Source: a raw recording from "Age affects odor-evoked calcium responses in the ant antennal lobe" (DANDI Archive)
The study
The authors image the antennal lobe of living clonal raider ants (Ooceraea biroi) during odour stimulation, to ask whether odour coding differs between young, nurse-like workers (about two weeks old) and older, forager-like workers (about two months old). Five general odorants, two alarm pheromones or paraffin oil solvent were given.

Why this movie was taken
It is one of many recordings in that collection, not chosen for what it shows, and may be uneventful. A 61-day-old worker received 48% ethanol, a general odorant, triggered from 2.4 to 7.4 s. GCaMP6s in Orco-positive olfactory sensory neurons reports calcium in their axons in the glomeruli. Right antennal lobe; up is lateral, right is anterior, though the picture may be rotated or mirrored. Top row: mean of 4 planes 25-70 µm deep; bottom: 4 planes 85-130 µm deep. Left: fluorescence, contrast set separately per row. Right: change from the first 3 volumes (dark grey none, brighter a rise, black a fall). 40 volumes, 1.21 s apart, 0 to 47.18 s; 0.385 µm per pixel. Only 8 of 33 planes are used, so some glomeruli are missed. Planes are aligned in x and y only; depth shifts can cause flicker or lobe-wide bright and dark mottling, and bleaching slow dimming.

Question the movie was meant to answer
Does calcium in the sensory axons change around the ethanol stimulus, and if so where, when and in which direction?

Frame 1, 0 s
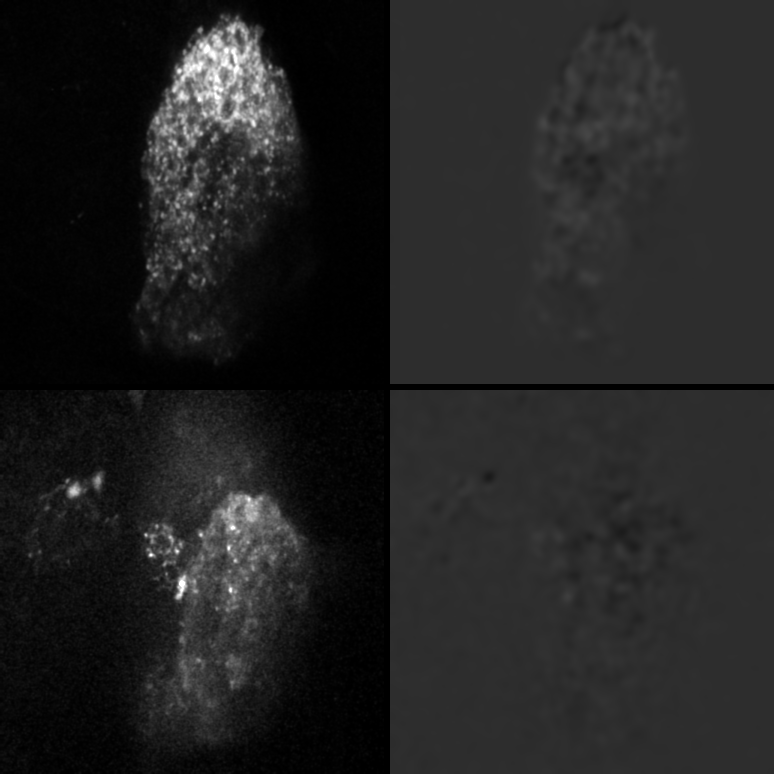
The antennal lobe is the ant's first olfactory relay, and here it is seen through its inputs. Olfactory sensory neurons in the antenna send axons into ball-shaped glomeruli, where they synapse on projection neurons and local interneurons. In insects generally, neurons sharing a receptor converge on the same glomerulus, so an odour becomes a spatial pattern of active glomeruli. Clonal raider ants have about 500, reflecting their expanded odorant receptor family. Orco is the co-receptor those receptors need to form ion channels; when an odorant opens them, spikes reach the terminals, calcium enters and GCaMP6s brightens. Ethanol will test which terminals in this forager-aged worker respond, and whether any fall below rest.

The axons are now at baseline, 2.4 s before the trigger. Resting GCaMP6s outlines a dense mass of terminals, strongest laterally in the shallower planes, with a speckled mesh that probably reflects terminals packed around many small glomeruli. In the deeper planes a small ring of bright terminals, probably a glomerulus, lies just posterior to the main mass, with sparser labelled axons beyond it. Brightness here mixes indicator level, axon density and depth, so it does not rank activity. The change map shows only faint mottling, as expected because this volume is part of its own baseline.

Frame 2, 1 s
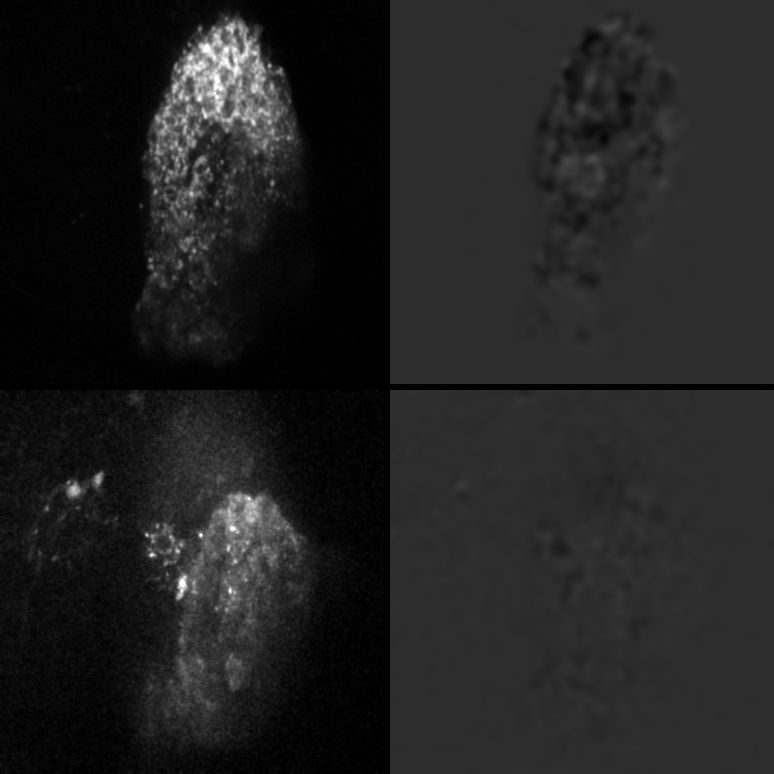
The sensory axons are still without ethanol, about 1.2 s before the trigger, so nothing here can be an odour response. The lobe has probably shifted slightly in depth: in the shallower planes, dark and bright patches are interleaved across the terminal mass, and the fine mesh of terminals itself is redrawn, with different terminals coming into view in the dim area just medial to the brightest zone. Calcium rising or falling in fixed glomeruli should instead change the brightness of a mesh that keeps its shape. Spontaneous firing, which insect olfactory neurons commonly show without odour, could add to the mottling but cannot be separated from movement here.

The deeper terminals, including the small ring, stay close to baseline. This mottling sets the standard for the shallow planes: an ethanol response must be stronger, or must persist in the same glomeruli over several volumes.

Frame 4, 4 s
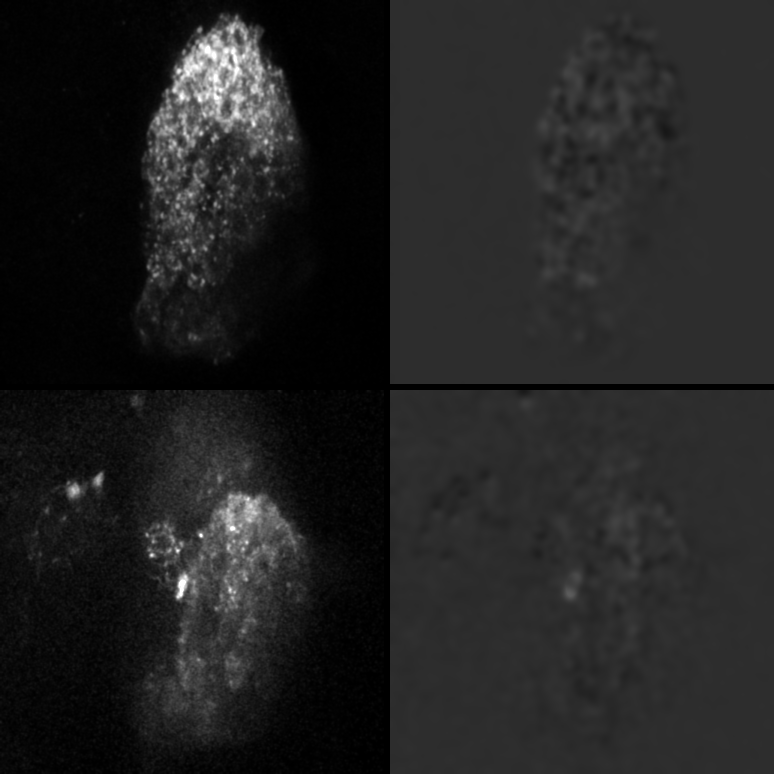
The sensory axons have now been exposed to the ethanol trigger for about 1.2 s, and no broad calcium response has appeared. Odour must still travel to the antenna, open receptors and drive spikes, and GCaMP6s rises slowly, so a weak signal in this first volume after the baseline would be unsurprising.

The best candidate is in the deeper planes: a compact, already bright axon or terminal cluster just medial to the small ring, at the posterior edge of the main mass, brightens without obviously changing place. The ring beside it does not clearly rise, which fits local calcium entry, but a slight depth shift could also make such a bright, small structure flare, so the rise needs to persist. The fainter gain across the lateral end of the deep mass is too close to the mottling at 2 s to call.

The shallow terminals show mixed small rises and falls, weaker than those before the trigger, so they provide no evidence of activation or suppression yet.

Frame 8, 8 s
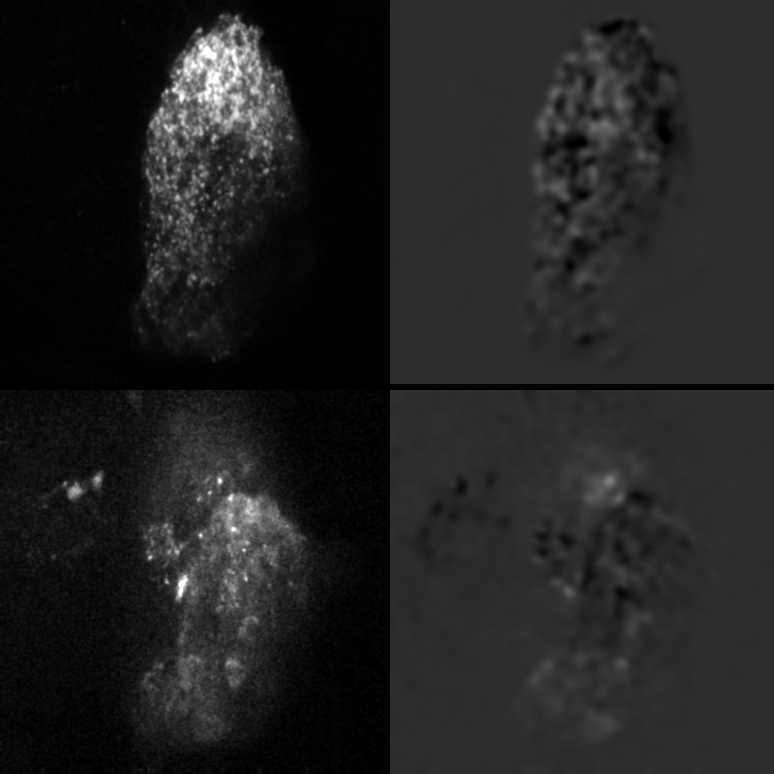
The sensory axons probably answer ethanol in one place: the terminals of a compact patch, about 16 by 10 µm, in the middle of the bright lateral mass of the shallow planes, the size of one glomerulus or a few small ones. Unchanged at 4 s, they brighten by about 6% at 5 s and 9% at 6 s while surrounding terminals stay near baseline. The mesh then still lies close to its baseline position, so local calcium entry fits better than movement. The gain reaches about 15% by 8 s, against 4% around it. The rise over several seconds fits odour delivery plus slow GCaMP6s. In another ethanol recording from this ant, the matching patch rises by about 30%, which supports an odour response, although it is weak here.

The deep axon cluster beside the ring stays up at 5 s, then fades from 6 s, before the trigger ends. Local calcium entry remains possible, but the ring darkens by about 14% at 7 s and the sparse posterior axons have been fading since 4 to 5 s.

By 8 s the lobe has probably shifted in depth as well. New puncta enter lateral to the deep mass, rounded outlines appear medially, and the shallow mesh outside the responding patch is redrawn in interleaved rises and falls. The darkening at the shallow anterior margin is therefore weak evidence for suppression.

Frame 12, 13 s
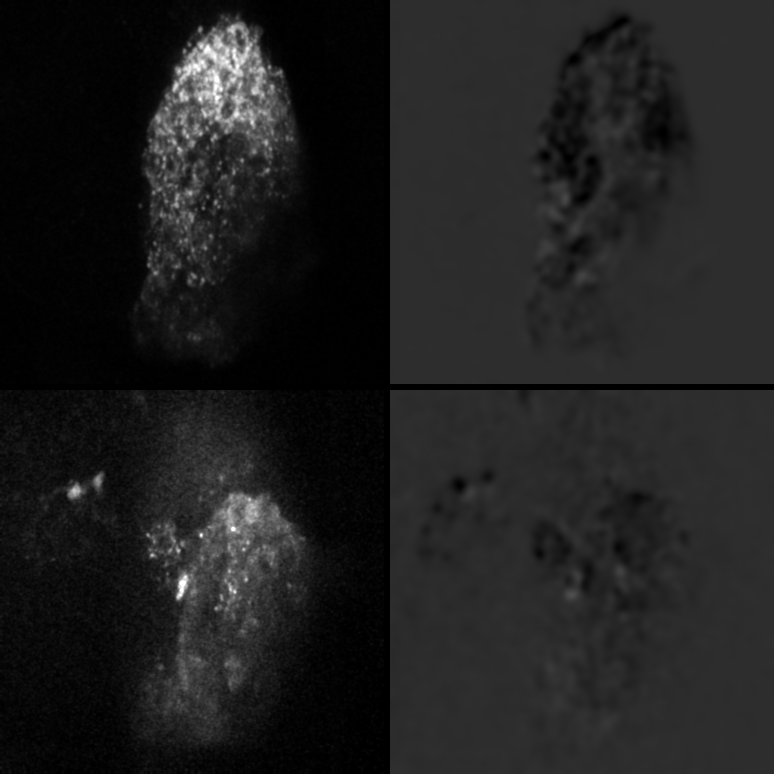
The probable ethanol response in the lateral glomerulus decays in the 6 s after the trigger ends, as expected when odour leaves and calcium clears from the terminals. Its gain falls from about 12% at 10 s to 5% at 12 s, and by 13 s it is only a patch that has dimmed less than the terminals around it. No new group of axons shows a convincing delayed rise.

Movement dominates elsewhere. The deep tissue seems to hold its shifted depth until about 11 s, then move back by 13 s. The deep lateral puncta and the rounded medial outlines fade together, while the shallow mesh changes from separate puncta to a more continuous network. An off-response could begin this late, but it would not explain terminals coming into and out of view at both ends of the lobe.

As the mixed pattern relaxes, a net loss remains along the shallow posterior, lateral and anterior margins. Its position along the lobe's edges, rather than in discrete glomeruli, suggests residual displacement with some bleaching, although suppression of terminals there is not excluded. The deep ring and sparse posterior axons stay below baseline before and after this return, so the shift at 8 s alone does not explain their dimming. Bleaching or lower resting calcium could contribute.

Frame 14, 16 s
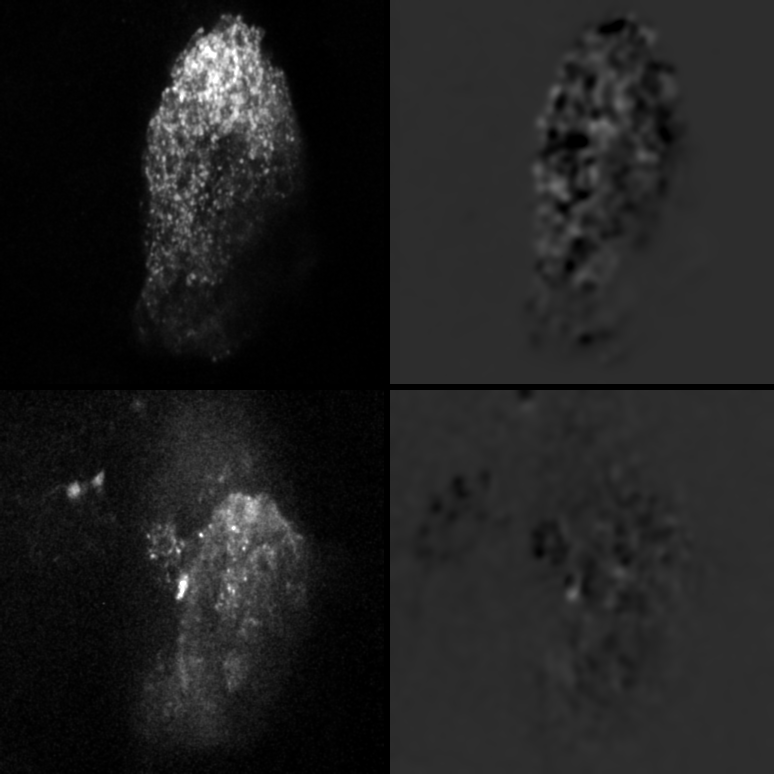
The sensory axons show no new coherent calcium response 8 s after the ethanol trigger ended, but the lateral glomerulus stays about 7% brighter than the terminals around it, perhaps a slow tail of its response. That tail is hard to separate from movement by 16 s. The shallow margin losses left open as possible suppression at 13 s shrink markedly by 15 s, then by 16 s break into fine, interleaved rises and falls as the terminal mesh is redrawn into smaller puncta. Recovery of suppressed terminals could explain the first step, but not the simultaneous opposite changes packed across nearly the whole shallow mass, so renewed tissue movement is more likely. The losses remaining at the lateral tip and anterior edge fit this, because a small shift matters most at an edge.

In the deeper planes, the bright axon cluster beside the ring keeps a small gain, but a loss lies right next to it. That pairing suggests slight displacement rather than sustained calcium entry. The ring and sparse posterior axons stay below baseline throughout, so their dimming is steadier than the shallow mottling; bleaching, a lasting depth offset or lower resting calcium could each cause it.

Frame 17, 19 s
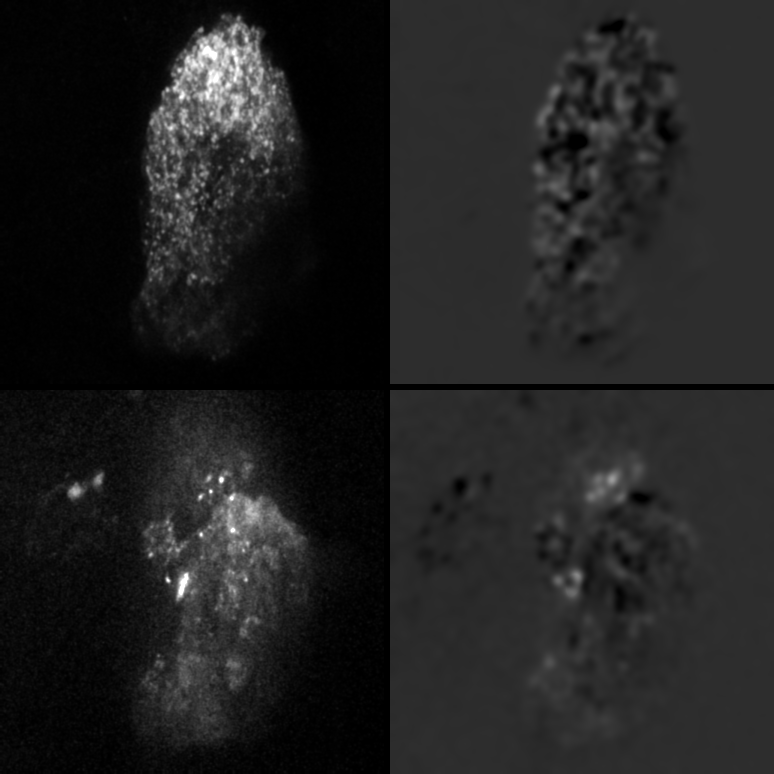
The lateral glomerulus's gain can no longer be told from movement by 18 to 19 s, and no other sensory axons show a convincing calcium response. Instead, about 9 to 10 s after the trigger ended, the deep tissue seems to return to the shifted position it held from 8 to 11 s. Between 16 and 17 s, bright terminals reappear just lateral to the deep mass and faint rounded outlines return medially, then the lateral terminals strengthen through 19 s. A sharp loss develops at the mass's adjacent edge, and the ring's terminals are redrawn, as expected if a different slice of the same axons enters view. Late or spontaneous calcium entry could brighten a few terminals, but would not readily produce these paired changes. Their recurrence without a second stimulus also weakens any link between the 8 s shift and ethanol. Body or brain movement, perhaps muscular or haemolymph-driven, probably causes both.

The cluster beside the ring brightens with a new neighbouring punctum, so its gain cannot be separated from this shift. The sparse posterior axons remain below baseline, while the shallow terminals keep their interleaved rises and falls.

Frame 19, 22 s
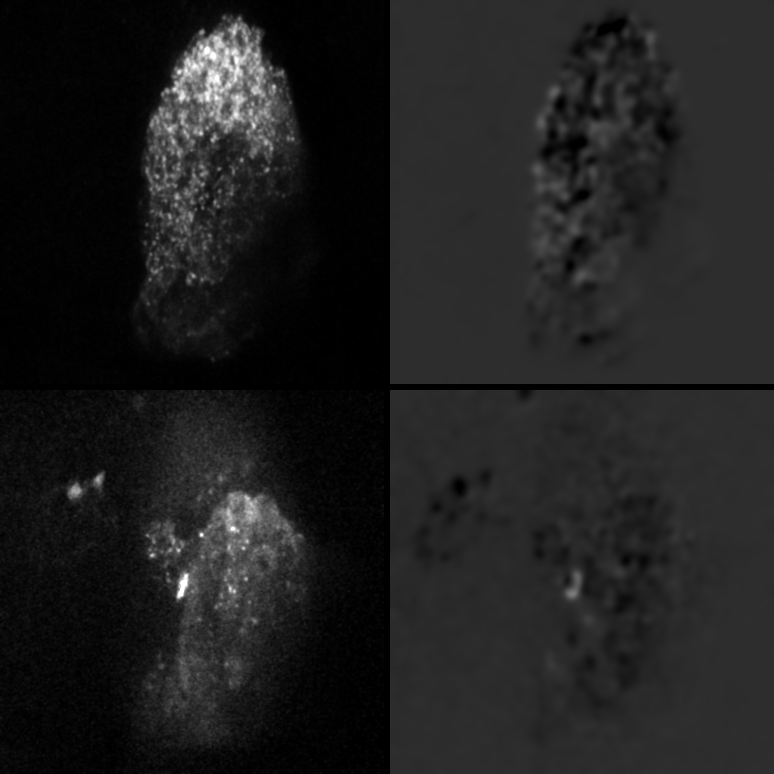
The deep tissue snaps back close to its baseline position about 14 s after the ethanol trigger ended, and the sensory axons show no new calcium response. The displaced view holds through 21 s; then, within one volume, the lateral puncta all but vanish, the loss at the adjacent edge clears and the faint medial outlines fade. Calcium decay could dim the puncta, but would not also refill the edge, so this supports the movement reading at 19 s.

With the deep tissue realigned, the sparse posterior axons stay below baseline and the deep mass is mildly dimmer in many places. A lasting depth offset now explains this less well than bleaching, though lower resting calcium remains possible. The cluster beside the ring loses its neighbouring punctum but keeps a crescent-shaped gain along part of its outline, more like a small residual displacement than uniform calcium entry.

The shallow terminals do not realign: their rises weaken while losses persist, so the two depths probably do not move as one rigid block.

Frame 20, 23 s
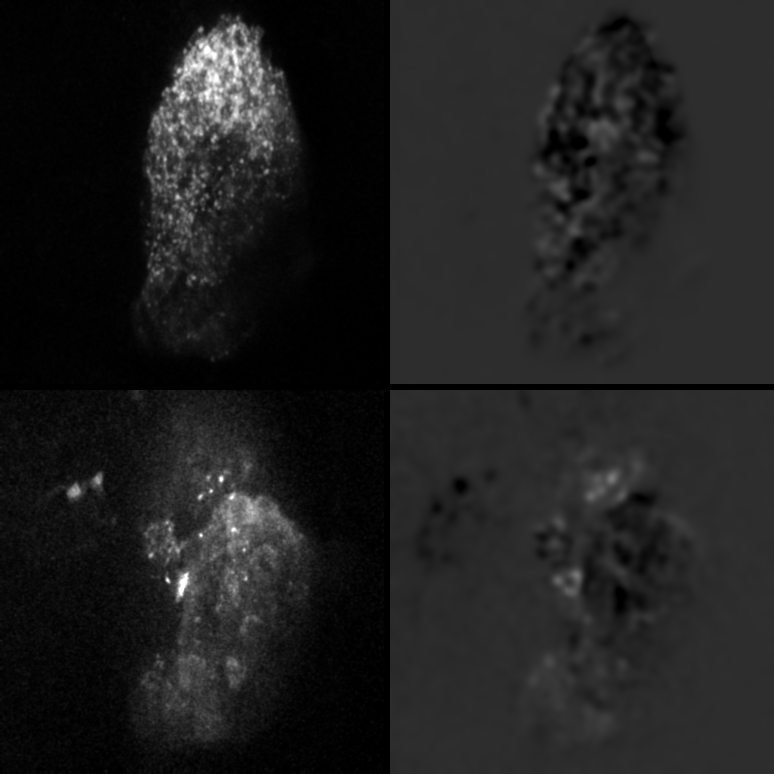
The deep tissue jumps back to its displaced position within one volume, almost 16 s after the ethanol trigger ended, so the sensory axons again give no evidence of an odour response. The same set of changes returns together: puncta appear just lateral to the deep mass, the mass loses signal at the adjacent edge and through its core, and rounded outlines, probably glomeruli, emerge medially. The cluster beside the ring regains its neighbouring punctum, and the ring is redrawn into paired gains and losses. Synchronised calcium entry would not readily reproduce this whole pattern a third time, so the realignment at 22 s was only a brief pause in repeated movement, probably of the body or brain.

The sparse posterior axons stay about equally dim in both positions, which further favours bleaching or lower resting calcium over displacement. The shallow losses deepen slightly along the anterior margin as the deep tissue jumps, suggesting that the shallow planes share some of the movement.

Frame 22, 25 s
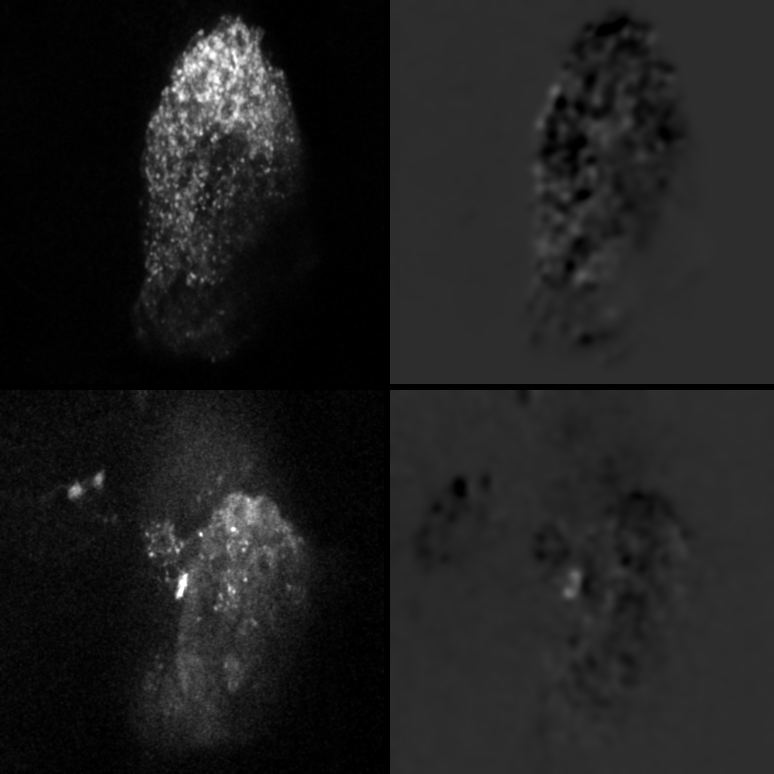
The deep tissue drifts back toward its baseline position over about 2.4 s, roughly 18 s after the ethanol trigger ended, and the sensory axons show no new coherent calcium response. At 24 s the lateral puncta are much weaker and the sharpest losses in the core begin to soften. By 25 s the puncta are gone and the medial outlines have slipped slightly below baseline. This return is slower than the one-volume jumps at 22 and 23 s, but puncta and sharp core losses again weaken together, as movement predicts. The mass does not refill completely: it stays about 9% below its starting signal, which fits bleaching or lower resting calcium.

The shallow terminals follow a different course: their mottling softens at 24 s, then sharpens at 25 s as the deep tissue realigns. This weakens the shared movement suggested at 23 s; the tissue probably deforms, or moves between scanning of the two depths. The diffuse shallow loss left at 24 s, like the persistently dim sparse posterior axons, also fits bleaching or lower resting calcium. The cluster beside the ring loses its neighbouring punctum again but stays nearly 20% brighter, so local calcium entry remains possible.

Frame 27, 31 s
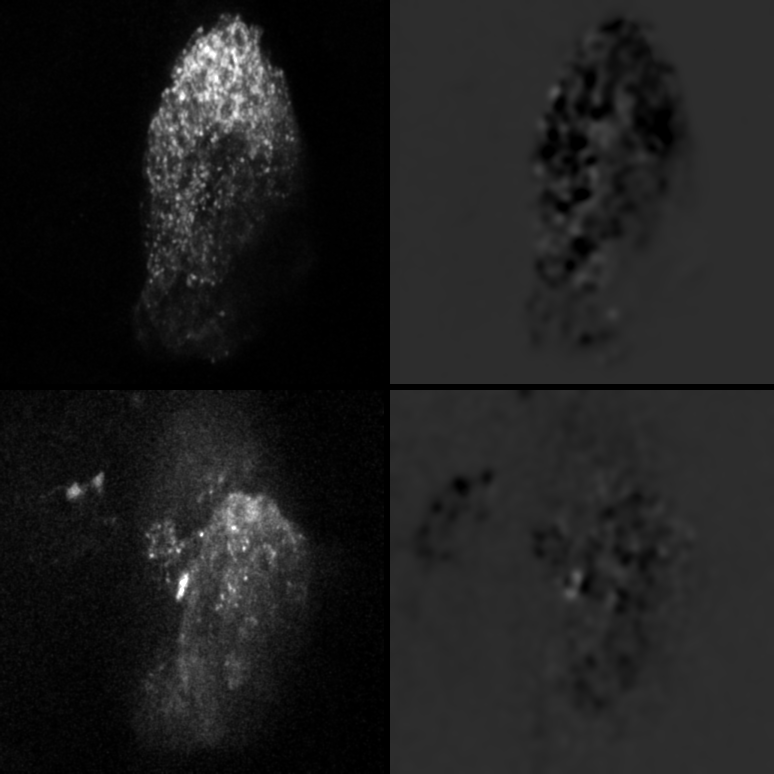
The deep tissue makes two more brief excursions, 19 and 23 s after the ethanol trigger ended, while the sensory axons still show no coherent calcium response. At 27 and again at 30 s, the lateral terminals brighten as the adjacent mass loses signal; the first shift relaxes over about 2.4 s, the second within one volume. With the jump at 23 s, the onsets fall about 3.6 s apart, unlike the displacement held from 17 to 21 s. Rhythmic muscle contraction or haemolymph pumping could cause this, but three events are few, and one volume every 1.21 s could disguise a faster rhythm.

The cluster beside the ring gains a neighbouring punctum with each excursion, and by 31 s its gain is smaller and borders a loss, weakening the case for local calcium entry left open at 25 s. The shallow anterior losses persist through both cycles and are deeper by 31 s, with the deep tissue realigned. A separate shallow displacement plus bleaching could explain this; lower resting calcium remains possible, but its lateness argues against direct suppression by ethanol.

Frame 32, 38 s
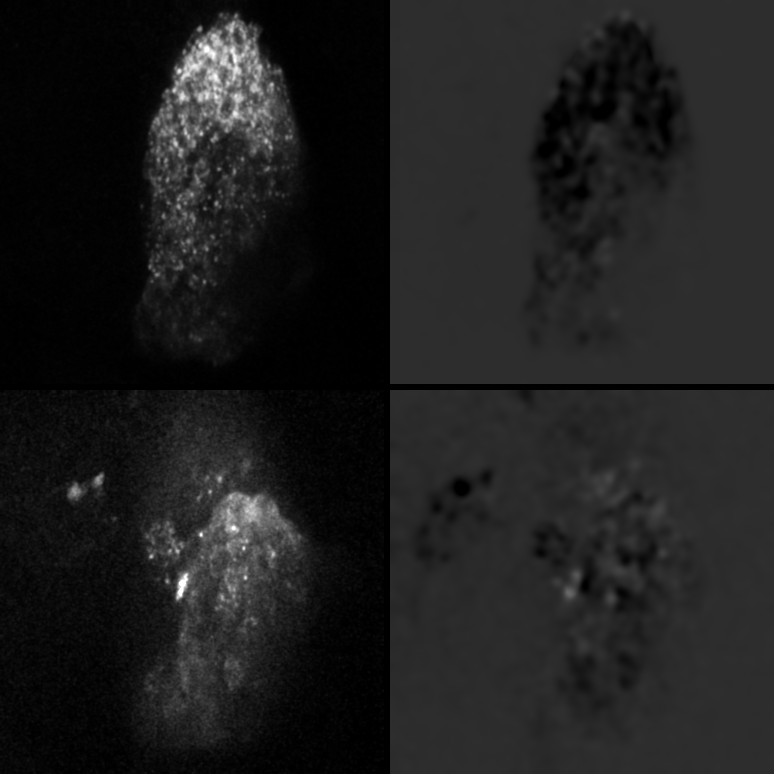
The sensory axons end this interval, about 30 s after the ethanol trigger, with a broader loss of GCaMP6s signal and no coherent rise. In the shallow planes, the mixed pattern of 31 s gives way by 38 s to near-continuous dimming of the lateral terminal mass and its margins. The loss is a similar fraction, roughly 15 to 19%, in bright and dim terminals alike; the change map damps dim tissue, so the anteromedial zone only seems spared. Bleaching would cause such an even loss, though a general fall in resting calcium could look similar. Neither readily explains the slight recovery at 34 s before the losses deepen again, so movement still contributes.

The deep tissue creeps rather than jumps: lateral terminals are barely visible at 34 s, emerge at 35 s, are clearest at 36 s and are still present at 38 s, with weaker losses in the adjacent mass than in earlier excursions. This slow, sustained drift weakens the 3.6 s rhythm suggested at 31 s.

The cluster beside the ring keeps its gain paired with a neighbouring loss, as slight displacement predicts. The sparse posterior axons stay dim, their brightest spot slightly more so.

